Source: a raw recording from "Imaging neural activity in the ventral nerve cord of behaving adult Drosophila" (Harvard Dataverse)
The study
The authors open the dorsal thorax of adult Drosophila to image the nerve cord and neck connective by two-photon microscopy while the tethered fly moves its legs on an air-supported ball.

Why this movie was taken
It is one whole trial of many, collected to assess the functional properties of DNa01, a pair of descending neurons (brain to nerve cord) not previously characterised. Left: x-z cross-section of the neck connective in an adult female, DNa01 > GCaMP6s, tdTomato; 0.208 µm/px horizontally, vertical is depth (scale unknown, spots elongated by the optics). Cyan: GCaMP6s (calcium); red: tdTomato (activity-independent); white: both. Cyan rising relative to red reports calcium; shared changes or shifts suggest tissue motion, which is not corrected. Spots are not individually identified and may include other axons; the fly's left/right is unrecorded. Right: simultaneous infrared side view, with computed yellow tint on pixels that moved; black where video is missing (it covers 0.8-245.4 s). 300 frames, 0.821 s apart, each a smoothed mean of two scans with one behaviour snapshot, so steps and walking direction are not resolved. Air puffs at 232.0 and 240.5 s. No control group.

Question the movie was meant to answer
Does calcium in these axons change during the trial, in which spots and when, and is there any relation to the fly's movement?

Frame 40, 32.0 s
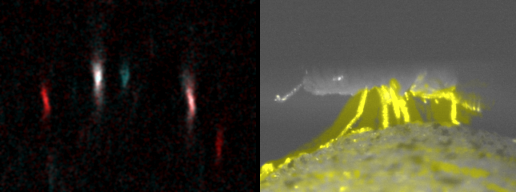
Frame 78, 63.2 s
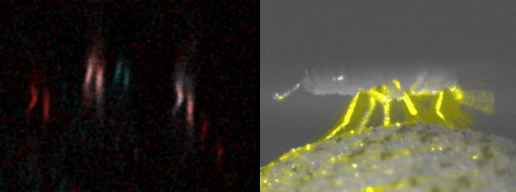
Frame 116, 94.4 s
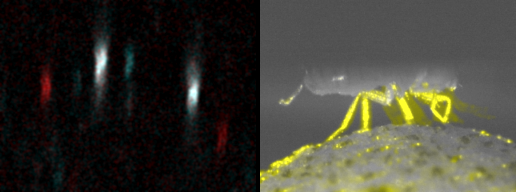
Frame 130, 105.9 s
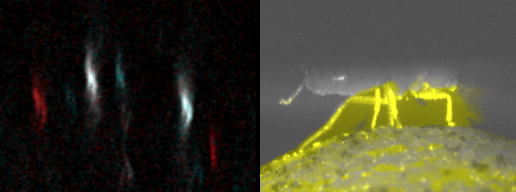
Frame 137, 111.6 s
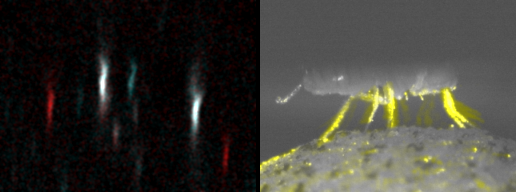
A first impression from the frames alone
The two axons separate while the fly is active, and the imbalance reverses within about 14 s. Seen: from 73.9 to 78.8 s the farther axon stays GCaMP6s-rich while the nearer sinks toward tdTomato; at 76.3 s the contrast is plain in compact, steady profiles. From 84.5 to 87.0 s, with legs and ball moving vigorously, the order reverses and the farther axon falls to its lowest since 68.1 s. Known: left-right differences in DNa01 activity accompany turning in other recordings. Inference: a sign change cannot come from fixed unequal expression, and a one-sided fall during vigorous movement cannot come from a pause. Drive to each axon is therefore partly independent of general walking state, and opposite turns are the leading candidate. Both axons follow walking so closely overall that this small difference signal could carry the steering information.

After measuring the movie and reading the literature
Two steering nerve fibres take turns being active
In a tethered fly that walks and pauses, calcium is first higher in one of two matching nerve fibres from brain to nerve cord and seconds later higher in the other; the source paper already reports such one-sided activity and links it to turning, which this movie cannot show.

DNa01 is a pair of neurons, one per side, sending commands from brain to nerve cord. The decisive test, comparing the imbalance with ball yaw, cannot be run on this movie, and a side-view substitute was insensitive. Opposite turning is therefore inferred from published work.

The observation itself is sound. The near axon's GCaMP/tdTomato ratio was 0.51-0.69 at frames 91-96 while the far axon ran at 0.88-1.26; at frames 104-107 they were at 0.83-1.07 and 0.61-0.84. The swing is far above measurement noise and visible in unregistered frames. Excerpting did not create it. Averaging two scans and oblique sectioning distort the profiles, but both channels are distorted together, and tdTomato stays in its usual range during both phases. Display clipping was excluded. Smoothing and the fixed contrast remain, but act equally on both axons.

Such reversals recur in 4 of 4 movies from 3 flies, 46 in all, measured about each movie's median. A model allowing the two axons to differ in lag and response curve removes about a third, leaving 30; the reversal in question survives.

Three measurements went against a simple steering reading. The difference is as variable in still frames as in moving ones. In fly1_1451 it drifts by more than one log2 unit during a 16 s rest, so the flat rest at 213-231 s here is not a general control. And fly 1 seldom crosses absolute parity. Slow indicator decay, unequal baselines or drive without walking could each contribute.

The reader's main inference, that drive to each axon is partly independent of general walking state, is supported. The claim that a pause cannot contribute is not: at frame 103 the fly is almost still and both axons decline; when movement resumes the near axon rises at once and the far one keeps falling. That sequence is not a rule: 29 of 46 reversals include a still frame against 26.5 expected by chance, and 17 include none. Nor is the imbalance always small: it exceeds 1 log2 unit after the puff at 232 s, when only the far axon rises at first.

The source paper already reports weak left-right correlation and one-sided events accompanying ipsilateral turns. Later work relates rotational velocity to the right-left difference in DNa01 spikes and calcium. What remains is one well-measured example of known behaviour.

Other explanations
1. Fixed unequal expression: cannot change the sign. At frames 92 and 105 summed ratios are similar (1.51 and 1.61) with opposite differences. <2%.
2. Motion, focus, clipping, averaging: channels share pixels; tdTomato, clipping and split-half checks are clean. About 3%.
3. Unequal lag, decay, baseline or saturation of GCaMP in the two axons: accounts for up to about a third of reversals (46 to 30; in fly1_1432, 14 to 4) and perhaps for the rest drift; not for this window. About 8% here.
4. One-sided recruitment at restart after a pause: fits this event. Both axons fall at still frame 103; then near rises at once while far keeps falling. As a general rule it fails: 29 of 46 reversals contain a still frame, against 26.5 expected in random windows of equal length, and 17 contain none. About 60% that it shapes this event; compatible with steering.
5. Another behaviour (posture, grooming): about 12%, not excluded.

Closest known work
Nearest: PMC6197219 (opened in passages), same preparation, line and probably data pool: one-sided DNa01 events accompany ipsilateral turns. Left as new: only the timing of one short, yaw-free example.
PMC12279373 (opened in passages): dual left/right DNa01 patch recordings; rotational velocity relates to the right-left firing difference. Spikes, not axonal calcium. Also DNa02 responding to lateralised odour during immobility.
PMC12778575 (opened in passages): DNa01 calcium in 10 flies; right-left ΔF/F difference linearly related to rotational velocity. Different indicator, yaw measured.
PMC9605690 (opened in passages): population imaging that cites DNa01 turn encoding.

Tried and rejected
- Turning from the side view: blocked cross-validated regression on moving frames gave r = -0.33, -0.09, 0.01, -0.22 for the raw difference, and one nominal positive (0.27, fly1_1451) after rough deconvolution out of eight tests. The same method recovers summed calcium over all frames (0.31-0.51) but barely within walking (0.03-0.10), so it is insensitive and not evidence against turning.
- 'Flat at rest' as a general negative control: failed.
- Pause-linked reversal as a general rule: not supported.
- Difference as a function of summed level: explains only 1-9% of variance.
- Lag between axons: best correlation at 0 frames in three movies, 1 frame in fly1_1432.
- Neighbouring GCaMP-rich spot: unrelated to the difference (r = -0.06).

